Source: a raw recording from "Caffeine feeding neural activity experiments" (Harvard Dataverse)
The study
Five starved, tethered female Drosophila with GCaMP6f and tdTomato in all neurons were imaged in 4-min trials before, during and after drinking sucrose alone (one fly), or sucrose with 8 mg/ml (one) or 40 mg/ml caffeine (three), to follow neural activity and behaviour. Controls are pre-feeding trials and the sucrose-only fly; trials of one fly are repeated measures.

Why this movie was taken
It is a post-feeding trial of high-caffeine fly 3, on an air-supported ball, starting 24.6 min after the start of the trial in which it was fed 40 mg/ml caffeine + 8 mg/ml sucrose. Top left: two-photon cross-section of the cervical connective, dorsal up (inferred), 0.48 µm/px across; green GCaMP6f (calcium), magenta tdTomato (anatomy), not motion-corrected. Axons appear as ellipses; the paired giant fibres lie at the dorsal midline. Top right: motion-corrected GCaMP dF/F, black 0 or less, blue 40%, red 100%, orange 200%, yellow 300%, white 400% or more; F0 comes from this trial's dim frames, and residual motion can mimic signal, mainly at edges. Bottom: side camera, head right, scale unknown. 243 frames, 0.986 s each, averaging 16 scans; the camera is averaged likewise, so moving legs or ball blur and steps are not resolved.

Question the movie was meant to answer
Does calcium activity in the connective change during this trial, where and when, and how does it relate to the fly's behaviour?

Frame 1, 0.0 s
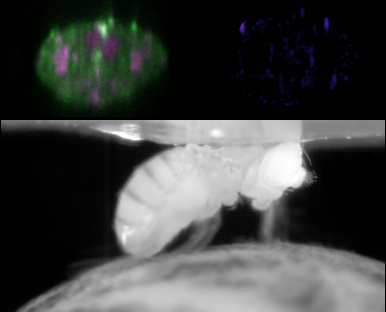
The cervical connective is the fly's neck cable: descending axons carry brain commands to the ventral nerve cord, which drives legs, wings and abdomen, while ascending axons return information about the body's movements. Spikes open voltage-gated calcium channels, so GCaMP6f brightens in active axons, and tdTomato shows where the axons lie. Caffeine can block adenosine receptors, inhibit phosphodiesterases and, at high doses, release calcium through ryanodine receptors. The trial asks whether a heavy dose, about 25 minutes after the feeding trial began, changes this traffic and the behaviour it serves.

For now the connective is near its baseline for this trial. Most axons show almost no dF/F, and the two giant fibres, large tdTomato-filled profiles at the dorsal midline, have little GCaMP signal and no clear rise. Small spots along the dorsal rim, strongest at one dorsolateral edge, may be a few active axons, but residual motion could produce them there. Because F0 comes from this same trial, a steady caffeine-induced elevation would be invisible.

The fly is not paralysed: its legs blur against the ball, so they moved within this one-second average, though gait cannot be read. Its abdomen is full and curled down to the ball, perhaps reflecting the meal or altered posture.

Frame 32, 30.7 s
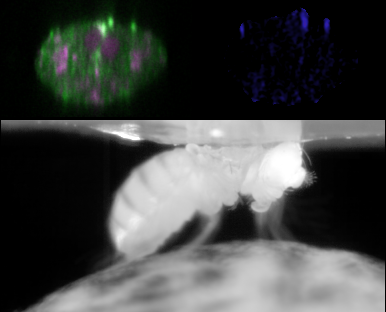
The fly keeps working its legs through this interval while the connective stays near its trial baseline, so ongoing movement is not accompanied by a large, sustained calcium rise across the axons. The legs are smeared in every sampled second and the ball's pattern shifts and blurs. The abdomen swings between pressed down on the ball and stretched rearward, so its posture is actively changing rather than fixed by the meal.

The activity that does occur is brief and dorsal. One dorsolateral site approaches 100% dF/F at 1.0 s with a weaker partner on the other side, and the same site flashes again at 16.8 s, fading over about two seconds. Around 4.9 s a dorsal midline patch above the giant fibres rises with a weak change across the connective, then flickers. At 29.7–30.7 s both dorsolateral sites and a paramedian site rise modestly, to about 40%. The sites repeat at the same places, and at 16.8 s GCaMP brightens there without any tdTomato rise, which favours a recurring group of active axons over tissue shift. The giant fibres themselves remain dim, and nothing here isolates a caffeine effect.

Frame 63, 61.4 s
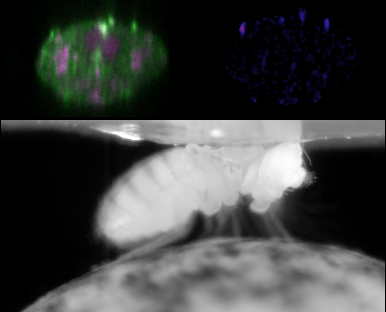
A dorsal axon group in the connective now fires in discrete bouts while most axons stay near baseline. Both dorsolateral sites and a paramedian site brighten at 34.6–35.6 s, reaching about 70–120% dF/F. They are nearly silent at 40.6 s, then produce a much larger burst at 46.5 s: all three sites rise together to about 160–250% and have mostly fallen again one second later. By 51.5 s they are quiet, and at 61.4 s the dorsolateral pair is back at a modest level, stronger on one side. At 46.5 s the GCaMP spots roughly triple in the uncorrected view on one side while tdTomato changes several-fold less, so calcium entry into active axons fits better than movement of the tissue. One-second rises and falls suit short spike bursts. The giant fibres show no clear response.

Leg movement continues throughout, and the hind legs sweep widely behind the abdomen at 45.5 s, just before the burst. The connective is quiet at 40.6 s despite moving legs, so the group does not simply track leg vigour. By 61.4 s the abdomen is held higher and hind legs reach back beneath it, perhaps in pushing or grooming. The abdomen was also raised at 51.5 s without this signal, so posture alone does not explain it either.

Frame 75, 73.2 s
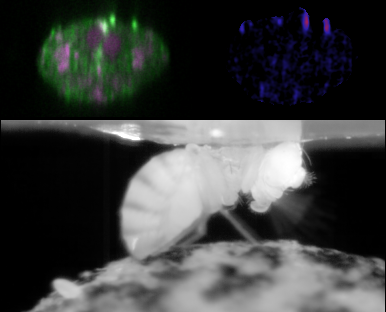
The fly appears to switch from walking to standing and working its forelegs. From 62.3 to 72.2 s its legs smear and an oval pale body on the ball is carried from in front of it, beneath it and out behind, as net forward walking would turn the ball. By 73.2 s the ball pattern and supporting legs are sharp, while the forelegs sweep a blurred fan ahead of the head, probably grooming or reaching. The abdomen curls down steeply, its tip on the ball. The oval could be an egg, but it came from ahead, so it was on the ball before this bout; no laying is visible.

During this walking the dorsal group fires one of its strongest bursts: at 64.3 s both dorsolateral sites and the paramedian site reach about 150–280% dF/F, with a modest signal a second either side. It goes nearly silent at 68.3–69.3 s despite moving legs, then returns weakly at 71.3 s before the stop. At 73.2 s the paramedian site and one dorsolateral site are near 75%; the dorsolateral signal now favours the side opposite that at 61.4 s. Silence during continued leg work argues against a simple walking signal. The giant fibres stay dim.

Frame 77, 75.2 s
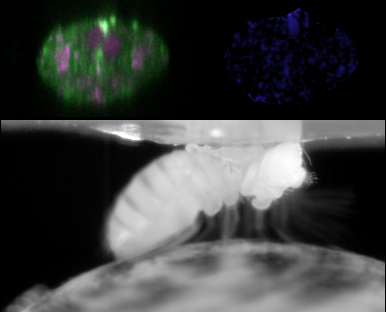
The fly's pause ends and it resumes stepping, while the dorsal activity present during the pause fades. At 74.2 s its abdomen lifts off the ball and stretches rearward, blurred by motion, as the ball starts to turn. By 75.2 s the legs are smeared, the forelegs sweep farther ahead, and the pale oval has moved farther back over the ball, consistent with forward walking. The abdomen tip is again at the ball surface but less steeply curled.

In the connective, the paramedian and dorsolateral sites that stood near 75% dF/F at 73.2 s weaken sharply by 74.2 s and are almost silent at 75.2 s, plausible for GCaMP6f decaying after firing stops. A weak patch then appears nearer the midline, above the giant fibres, so different axons may be active. Activity in the pause and loss on restarting could reflect posture or foreleg signals, but the sites were also active before the stop and much more strongly during walking at 64.3 s. The giant fibres stay dim.

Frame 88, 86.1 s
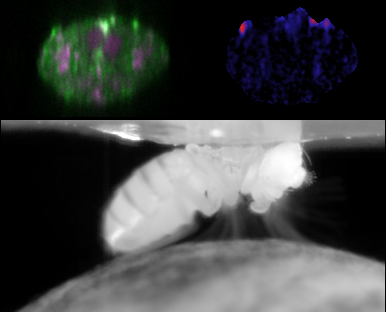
The fly alternates between slower and faster leg work, and the connective's bilateral dorsolateral activity returns only at the end, during vigorous movement. At 79.2 s its supporting legs are fairly distinct, the abdomen is curled more steeply and the axons are nearly silent. At 82.1 s the ball pattern is sharp, suggesting slow turning, and GCaMP rises weakly near the dorsal midline. By 86.1 s the legs smear into broad fans and the ball is strongly blurred, probably fast stepping, although its direction cannot be read.

At 86.1 s one dorsolateral site reaches about 100% dF/F and the other about 65%, with the paramedian site between them and a weaker midline rise. The GCaMP spots brighten in the uncorrected view while the tdTomato profiles barely change, which favours calcium entry into active axons over tissue shift. Because these sites were also active during the pause at 73.2 s, they may carry an intermittent motor or sensory signal not tied to stepping speed. The steep curl with silent axons at 79.2 s argues against abdominal posture alone. The giant fibres stay dim.

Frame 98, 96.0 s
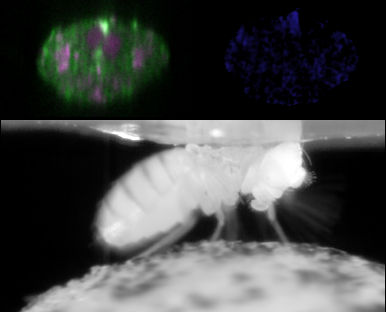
The fly ends a bout of leg work by pausing again, and this time the dorsolateral axons are almost silent in the pause. Their activity from 86.1 s is gone by 88.1 s, and only a weak bilateral flicker, about 30–45% dF/F, returns at 95.0 s while the abdomen is still moving. At 96.0 s the ball pattern and supporting legs are sharp while the forelegs sweep ahead of the head, much as at 73.2 s. Dorsolateral silence here argues against those axons simply signalling a pause or foreleg sweeping. The abdomen is now held off the ball rather than curled onto it, so a posture-dependent contribution remains possible.

The dorsal midline site above the giant fibres behaves separately from the pair. It is active at 87.1–88.1 s, nearly silent at 90.1–91.0 s, then rises again at 92.0–94.0 s as the ball blurs. A weak rise across the connective accompanies both of its active periods, so it may be the strongest part of a wider, movement-related signal, although a weak midline signal persists in the pause. The giant fibres stay dim.

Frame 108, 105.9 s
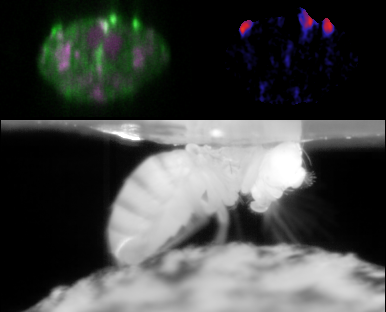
The dorsal axon group fires again, in its longest bout so far, just before the fly pulls its abdomen down. The fly resumes stepping, with the ball blurring from about 99 s, yet both dorsolateral sites stay quiet through 102.9 s and only the weak midline and broad signal persists. At 103.9 s both sides and a paramedian site rise together to about 150–270% dF/F, similar to the bursts at 46.5 and 64.3 s. Those lasted about a second, but here the dorsolateral sites are still near 110% at 105.9 s, with faint streaks deeper in the connective. In the uncorrected view the GCaMP spots brighten far more than tdTomato does there, so calcium entry into active axons is likely.

At 103.9 s the abdomen is still stretched rearward and off the ball; by 104.9 s it is steeply curled with its tip down. That order weakens the idea that these axons report a curled posture, and would fit a command or preparatory signal for abdominal bending. The link is not fixed, however: the earlier bursts at 46.5 and 64.3 s came without such a switch, and the abdomen also reached the ball around 99 s without this activity. The giant fibres stay dim.

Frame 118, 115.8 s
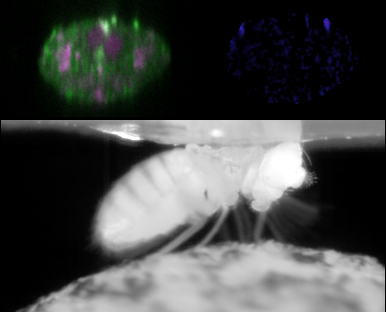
The dorsal axons stop firing soon after the abdomen comes down, so the fly does not need their sustained activity to hold the curl. The dorsolateral and paramedian signals have almost gone by 107.9 s, yet the abdomen tip stays on or near the ball through 113.8 s. A brief command that starts bending could still fit. However, a smaller, mostly one-sided bout builds from 112.8 s to about 100% dF/F at 113.8 s, and this time the abdomen next lifts and stretches rearward by 115.8 s. That weakens a specific curl command; these axons may instead relate to posture changes in either direction, or only coincide with them.

The midline site above the giant fibres rises separately at 110.8 s, when the ball is strongly blurred, supporting its loose link to fast leg work, although residual motion remains possible. By 115.8 s the ball pattern and supporting legs are clearer while the forelegs sweep, probably a slowing or pause, with only weak dorsolateral activity left. The giant fibres stay dim.

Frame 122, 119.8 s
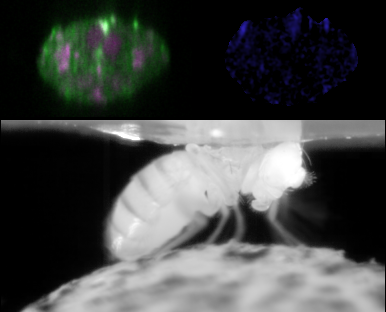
The fly brings its abdomen back down before the dorsal axons fire, the reverse of the order at 103.9–105.9 s. The tip drops close to the ball by 116.8 s and is curled onto it by 117.8 s, while the dorsolateral pair shows only its weak residual signal. Only at 118.8 s do one dorsolateral site and a paramedian site jump to about 110–150% dF/F, and by 119.8 s both have nearly faded. This argues against a necessary command to start bending; feedback from the curled abdomen or from ball contact would fit better here, but the curl outlasts the burst. The same GCaMP spots brighten in the uncorrected view with little tdTomato change, so the burst is mainly calcium even though it lasts about one sample.

The forelegs keep sweeping while the supporting legs stay fairly distinct, probably grooming or reaching during slow stepping. The midline site above the giant fibres rises only weakly, to about 20% from 116.8 s, which fits slow leg work and says little about its link to faster movement. The giant fibres stay dim.

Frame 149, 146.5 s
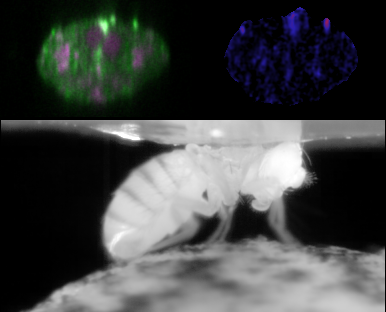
The fly now keeps its abdomen low, with the tip at or near the ball in most samples, yet the dorsal axons still switch on and off. Holding this posture therefore doesn't require steady firing. A modest bilateral bout peaks at 133.6 s, near 70% dF/F, and a much sharper one at 141.5 s takes one dorsolateral site and the paramedian site to about 140%. That burst coincides with a brief stop: the ball pattern is sharp and the legs are drawn together. The abdomen bends more deeply only in the following second, while the pair fades to about 75%. The pair is quiet at 128.7 s with the abdomen curled and at 137.6 s with it straighter, so curl neither suffices nor is clearly needed.

The dorsal sites are separable. At 124.7 s the paramedian site leads with one dorsolateral site; at 128.7 s both are silent while the midline site brightens, together with a slight wider rise. With the tdTomato profiles steady, that exchange favours different axons over rim motion. By 146.5 s one dorsolateral site remains near 75%, with the midline site and a weak, broad rise that has built up across the connective since about 143 s. The forelegs, sweeping earlier, are now mostly planted, so this activity doesn't need vigorous leg work. The giant fibres stay dim.

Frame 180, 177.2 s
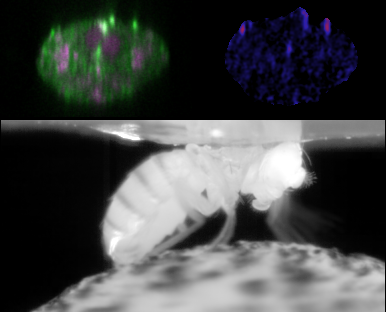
The fly goes through a sustained bout of leg work and then pauses, and its dorsal axons burst in both states. From 151.4 to 162.3 s the ball and legs blur and a weak, broad GCaMP rise fills the connective, with the midline site strongest at first. Within this bout the dorsolateral and paramedian sites fire sharply at 157.4 s, reaching about 150–175% dF/F on one side, and again at 163.3 s at about 145–205%; each burst decays over two to three seconds. The broad rise dips at 167.3 s, returns at 169.2 s, and is lowest at 171.2–173.2 s. It may reflect many axons being slightly more active during walking; in fly brains activity rises widely during walking but not during grooming (PMC10168698).

At 171.2–172.2 s, as the ball and supporting legs become sharp, the same group bursts again to about 170–180%, with the abdomen straighter and off the ball. The bursts thus occur in stepping and in a pause, with the abdomen low or lifted, so neither leg work nor curl depth explains them. By 177.2 s the abdomen is curled down again, the forelegs sweep, and a weaker bilateral signal persists near 75%. The giant fibres stay dim.

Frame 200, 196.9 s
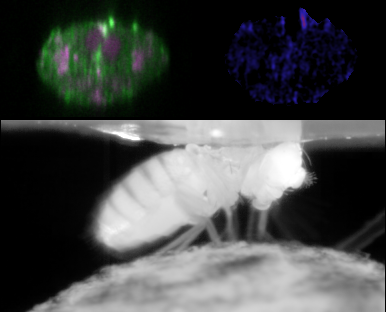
The fly goes from holding its abdomen curled with forelegs sweeping, through vigorous stepping, to lifting the abdomen clear of the ball, and the dorsal axons burst at several points in this sequence. They are almost silent at 180.1 s although the curl persists, so their firing again doesn't maintain that posture. At 182.1 s one dorsolateral site and the paramedian site reach about 90–115% dF/F with the supporting legs planted. After a strongly blurred second at 190.0 s, when the pair is only near 60%, a stronger burst at 191.0 s takes the same two sites to about 150–170%. It has largely decayed by 194.0 s with the abdomen curled.

The weak, broad GCaMP rise is strong at 182.1–187.0 s but drops to its lowest level at 190.0 s despite strong leg movement, then returns a second later. That weakens its link to walking; brain state or a slight tissue shift could also change it.

At 196.0 s both dorsolateral sites and the paramedian site rise together to about 60–80% as the abdomen moves. By 196.9 s the abdomen stretches rearward, off the ball, and only the paramedian site remains, near 65%. The giant fibres stay dim.

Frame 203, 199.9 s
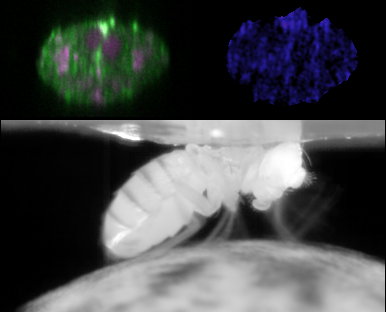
The fly pulls its abdomen back onto the ball without the dorsolateral axons clearly firing as it drops. The abdomen is stretched rearward and clear of the ball at 196.9 s, but one second later its tip is down, and it stays there while the pair remains below about 50% dF/F. These axons therefore do not reliably report the curl or the ball contact. They had risen modestly about two seconds before the tip came down, so a delayed contribution to the movement cannot be excluded.

The paramedian signal left from that rise fades as the abdomen drops, and by 199.9 s the midline site above the giant fibres brightens instead. The uncorrected GCaMP view shows the same exchange between neighbouring spots while the tdTomato profiles stay put, so the paramedian signal at 196.9 s was probably at least partly real calcium.

The weak, broad rise also strengthens at 199.9 s, as the ball blurs after a sharper moment at 198.9 s and the forelegs sweep. With the abdomen nearly still, this fits leg movement or arousal better than abdominal posture, although the link failed at 190.0 s. The giant fibres stay dim.

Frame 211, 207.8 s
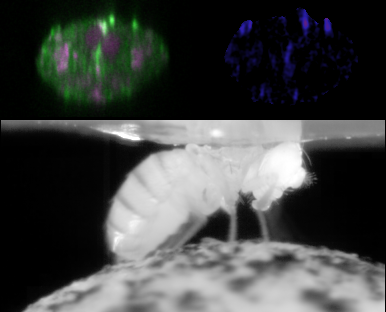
The dorsal axons burst twice around abdominal movements in this stretch and fall silent between. At 200.9 s the abdomen steepens with its tip on the ball, and one dorsolateral site and the paramedian site jump to about 160–200% dF/F, with the other side near 95%. They decay with a small rebound at 202.9 s, are weak by 203.9 s and almost silent at 204.9 s, when the abdomen is lifted clear. A second, one-sided burst comes at 205.9 s, near 100%, while the abdomen is on its way down, and it is already fading when the tip is curled again at 206.8 s. The tdTomato profiles stay put, favouring real calcium entry. This stretch alone would suit a signal linked to downward bending, but the burst at 171.2–172.2 s came with the abdomen lifted, so the match may be chance. Leg posture shifts alongside the bends, so it could contribute.

The weak, broad rise falls from 203.9 to 204.9 s and stays low as the fly pauses at 207.8 s, with the ball sharp and visible legs planted. That fits leg movement or arousal, but a deeper midline streak and the dorsal sites persist, so these axons are separable from it. The giant fibres stay dim.

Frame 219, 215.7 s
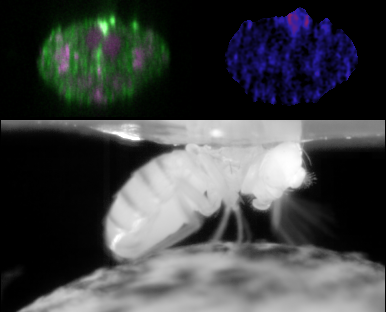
The fly leaves its pause for foreleg sweeping and then vigorous leg work, and a weak GCaMP rise spreads across much of the connective. The connective is still mostly quiet at 208.8 s, when the legs reposition, but the broad rise is present by 210.8 s with the forelegs sweeping. It persists at 211.8–212.8 s although the ball pattern is clearer, so it fits leg movement or arousal better than ball speed. Many descending and ascending axons may each contribute a little.

The midline site above the giant fibres rises with it at 210.8 s, weakens by 212.8 s, and returns to about 60–70% dF/F at 214.8–215.7 s as the ball blurs and the middle legs sweep. This again suggests a loose link to vigorous movement.

The dorsolateral group follows another course. It rises to about 70–90% at 208.8 s, then fires one of its strongest bursts at 213.8 s, when both sides and the paramedian site reach about 125–220%, and falls by more than half one second later. This comes just before the vigorous stepping, with the ball pattern still fairly sharp and the abdomen low. Large abdominal bends are therefore not required. The giant fibres stay dim.

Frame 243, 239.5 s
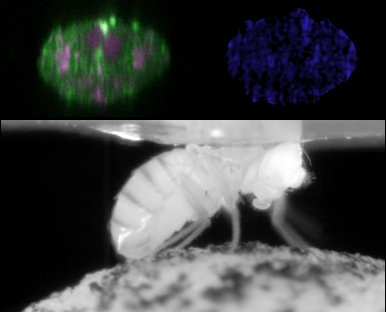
The fly winds down from vigorous leg work to near-standing with its forelegs still sweeping, and the connective's axon groups change separately. The abdomen lifts and stretches at 218.7 s, then stays low. The midline site above the giant fibres is near 75% dF/F at 219.7 s and fades by 223.7 s as the ball's pattern sharpens. The broad rise falls too, supporting a loose link between both signals and leg work. However, both return at 236.5–238.5 s, and a weak broad signal is still present at 239.5 s, when the fly is nearly still, so brain state or residual motion may contribute.

The dorsolateral axons burst three times, each with a paramedian site: at 224.7 s on both sides, to about 80–95%; at 227.6 s mainly on one side, near 80%; and most strongly at 232.6 s, when that side reaches about 140%, the paramedian site about 195% and the other side about 100%. They are quiet at 231.6 s, one second before. At 235.5 s the other side leads, near 75%. The abdomen stays low and the ball nearly still around the largest burst, so it needs neither stepping nor a large bend. The sides can be driven unequally, perhaps by intermittent motor or sensory signals that this view cannot identify. The giant fibres stay dim, and this trial alone cannot attribute these bouts to caffeine.

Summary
The cervical connective carries descending commands to the ventral nerve cord and ascending reports back to the brain, and GCaMP6f brightens as calcium enters firing axons. Throughout this trial most axons stayed near baseline while a dorsal group, a dorsolateral pair with a paramedian site, fired in bursts of one to a few seconds. The strongest came at 46.5, 64.3, 103.9 and 213.8 s (about 125–280% dF/F), with others at 141.5, 157.4, 163.3, 171.2, 191.0, 200.9 and 232.6 s. Bursts came about every 16 s up to 141.5 s and about every 8 s afterwards. A midline site above the giant fibres rose and fell mostly with a weak signal across the connective, not with the bursts. From about 143 s that broad signal also settled at a higher level, about 6–7% in the uncorrected GCaMP, while tdTomato changed by about 1%. Meanwhile the fly alternated stepping, pauses and foreleg sweeping, and repeatedly curled and stretched its abdomen. The giant fibres showed no burst-like response.

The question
The movie answers this partly. Calcium activity does change, in the dorsal bursts and the weak midline and broad signals, and tdTomato changed several-fold less than GCaMP in the bursts, favouring real calcium over motion. Bursts occurred in stepping (64.3, 163.3 s) and in pauses (171.2, 232.6 s), before a curl (103.9 s) and after one (118.8 s); averaged over all bursts, abdominal posture and ball blur changed no more than expected by chance. The midline and broad signals were only loosely higher when the ball blurred, in keeping with reports that walking-related descending axons lie across the dorsal connective (PMC9605690). One-second averaging hides steps and fine timing. The sucrose-only fly, 24 and 41 min after its feeding trial began, also shows brief dorsolateral bursts at least as strong, so the bursts themselves are not evidence of a caffeine effect. Without this fly's pre-feeding trial, caffeine's effect cannot be judged.

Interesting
The dorsal bursts roughly doubled in frequency in the second half without an obvious change in behaviour to match. This could reflect rising arousal, gut or internal signals, or chance. I am confident of the change within this trial but not of its cause; comparing this fly's earlier and later trials with the sucrose-only fly would test it.

The burst axons matched no behaviour that this camera resolves. Some ascending neurons signal proboscis extension or grooming rather than leg movements (PMC10076225), so they might report an action blurred or hidden here. I hold this loosely; full-rate video of the mouthparts and legs with cell-type-specific drivers would test it.

The fly repeatedly put its abdomen tip on the ball, and a pale oval, possibly an egg, rode on the ball from in front of the fly to behind it at 62.3–73.2 s. Substrate probing related to egg laying, or a full gut, could explain the posture. I am unsure, since no laying was visible; comparing mated, virgin and sucrose-fed flies with close-up video would test it.

